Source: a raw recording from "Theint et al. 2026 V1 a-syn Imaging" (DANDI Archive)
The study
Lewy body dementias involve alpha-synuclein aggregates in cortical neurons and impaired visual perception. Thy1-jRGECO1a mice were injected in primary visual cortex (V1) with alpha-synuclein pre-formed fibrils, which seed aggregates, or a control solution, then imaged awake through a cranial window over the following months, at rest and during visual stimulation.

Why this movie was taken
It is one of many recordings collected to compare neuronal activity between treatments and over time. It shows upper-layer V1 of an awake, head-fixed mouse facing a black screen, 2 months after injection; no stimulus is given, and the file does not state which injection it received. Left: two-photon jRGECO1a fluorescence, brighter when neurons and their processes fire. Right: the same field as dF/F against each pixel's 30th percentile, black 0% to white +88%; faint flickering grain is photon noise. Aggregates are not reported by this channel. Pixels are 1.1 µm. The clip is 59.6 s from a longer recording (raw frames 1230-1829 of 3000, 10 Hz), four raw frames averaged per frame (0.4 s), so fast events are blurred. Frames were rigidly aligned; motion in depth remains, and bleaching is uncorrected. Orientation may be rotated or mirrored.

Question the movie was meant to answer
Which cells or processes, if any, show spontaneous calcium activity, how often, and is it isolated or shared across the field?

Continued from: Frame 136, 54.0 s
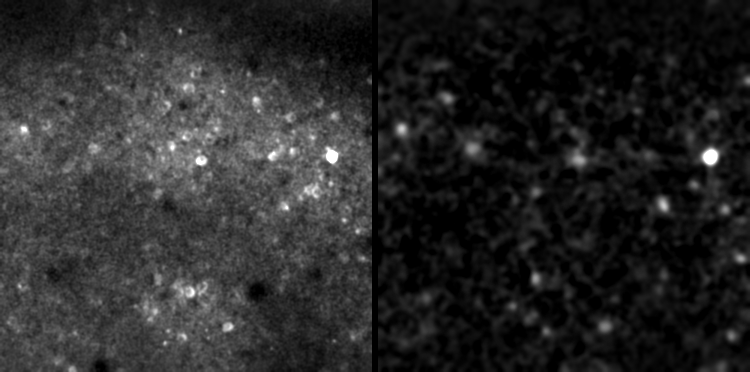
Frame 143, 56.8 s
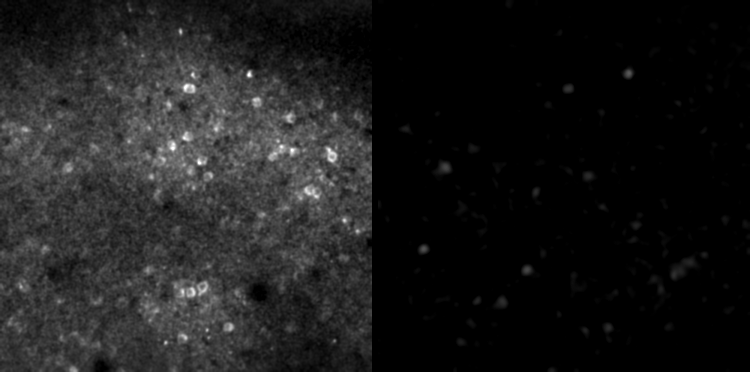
The network's long single-cell episode ends and firing passes to other neurons, before the field falls to near silence. The right-hand neuron stays at the top of the dF/F scale through 54.4 s, weakens at 54.8 s, is faint at 55.2-55.6 s and reaches baseline by 56.0 s, when its ring shape is back. This fall takes longer than the indicator's own decay, so spiking probably dwindled rather than stopped at once, and it begins while the neuropil is rising, so it does not simply follow the haze.

As it fades, a left neuron that was already raised saturates at 54.8-55.2 s, then declines over about a second. A cell right of centre is active only at 54.8 s. The left-edge cell, active since 51.6 s, dips and brightens again at 56.0 s, probably a further burst, while an upper central ring and its neighbour are raised at 56.4 s.

From 56.0 to 56.8 s the haze falls from about 6% above to 9% below its usual level, and no soma is strongly active. The somatic and neuropil lows coincide and the resting rings keep their arrangement, so a real drop in synaptic drive is likely.

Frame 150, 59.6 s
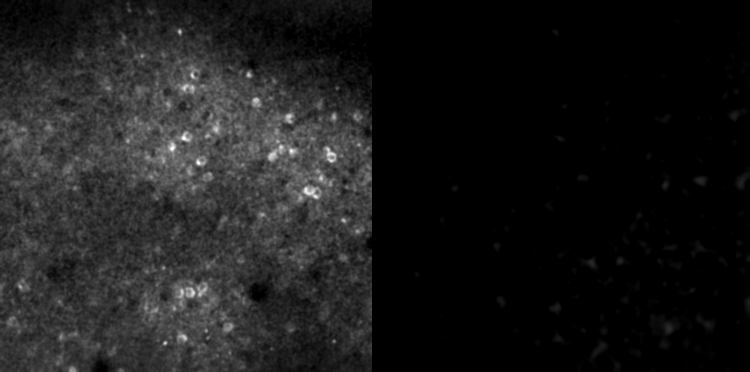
The network stays near silent until about 57.6 s, then makes one brief recovery and falls quiet again. The neuropil climbs from 10% below its usual level at 57.2 s to only slightly above it at 58.4 s, so this is a return to ordinary activity rather than a large event. Two distant neurons, one central and one at the lower margin, lead it, filling in strongly by 58.0 s and still bright at 58.4 s. The central one is the neuron that fired at 3.2 s, and a short signal again appears on the same side of its soma, which strengthens the reading of that process as its dendrite. Most bright rings, including the lower cluster, change little, so a shared input or arousal change may have raised excitability while only a few cells reached spiking.

At 58.8 s both cells are weak, a fall that fits calcium clearance, while a neuron right of centre becomes active. Two left neurons are raised at 58.4 and 58.8 s; one still leaves a faint trace at 59.2 s.

By 59.6 s almost every soma and most of the haze are at baseline. The clip thus shows mostly short activations of a few cells at a time, clustered into busier and quieter moments that loosely follow shared neuropil swings.

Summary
Pyramidal neurons in upper-layer V1 turn spikes into brief calcium rises, which jRGECO1a reports; in V1 its signal halves in about 0.1-0.4 s [PMC6181368, PMC4846379]. Ongoing synaptic input and arousal can drive this firing without a stimulus. Here a changing set of somata took turns, with typically three of about 150 active sites raised in any 0.4 s and most bright rings near baseline.

Activity came in clusters, for example at 1.2, 7.2, 11.6, 14.0, 30.4 and 35.2 s. The busiest stretch ran from 51.6 to 56.0 s and peaked at 53.6 s with twelve sites and the largest neuropil rise. Within it a right-hand ring stayed at the top of the dF/F scale from 52.8 to 54.4 s, outlasting a central partner. Strong single-cell events included a lower-left neuron (28.4 s), an upper-right neuron (40.8 s) and a lower-margin neuron (48.4-50.4 s).

Neuropil swung up to about 12% above and 10% below its usual level. The arrangement and contrast of resting rings stayed nearly constant, with a slight change at 52-56 s, so small movement in depth may colour weak changes but is a poor explanation for most events. Overall dimming was about 2%, too little to explain the late quiet.

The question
Largely answered for this minute. About 150 sites, nearly all somata with a few probable dendrites, rose by more than 30% above their surroundings. About half did so once, 29 twice and 45 three to eight times, roughly two events per active site. Events typically lasted 0.8 s and 85% ended within 2 s. Activity is sparse but not independent: the number of active sites varied about twice as much as expected if each fired at unrelated times, and it rose and fell with neuropil (correlation 0.57). Many single events were still isolated (27.6, 40.8 s).

Counts depend on the detection threshold, averaging blurs onsets, and signal from surrounding neuropil could inflate some sharing. One minute samples few events per cell. The movie cannot identify the treatment or show any effect of alpha-synuclein.

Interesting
1. Some neighbours are partly coupled. A touching pair right of centre fired together at 7.2, 16.0 and 23.6 s but separately at 11.2, 13.6 and 18.4 s (correlation 0.36; about zero for distant cells), and two right-hand cells did likewise at 26.8-28.8 s (0.5). Other neighbours took turns (34.0-34.8 s). They may share some inputs and not others. Confidence is moderate, because events are few and signals can spill between touching cells. Longer, faster recordings with neuropil subtraction could test this.

2. Somata and neuropil are loosely linked. Busy moments tend to come with high haze, yet neuropil rose with few somata (8.8, 43.2 s) and strong cells fired when it was low (27.6, 40.8 s). Neuropil in V1 can be coherent over long distances without a stimulus [PMC5519560], so shared input may set excitability while each cell's own inputs set its spikes. Confidence is moderate for the link, low for its cause. Simultaneous pupil, running and local field potential recordings, with a calcium-independent fluorophore to track motion, could separate arousal, synaptic drive and displacement.

3. Thin processes light up with active somata (1.2, 3.2, 14.0, 53.2 s), and the central neuron shows a signal on the same side at 3.2 and 58.0 s. Back-propagating spikes are the likely cause, though local dendritic input is possible. Confidence is moderate that these are dendrites, low for the cause. Sparse labelling with fast soma-dendrite imaging could establish connection and order; targeted somatic stimulation could test back-propagation.

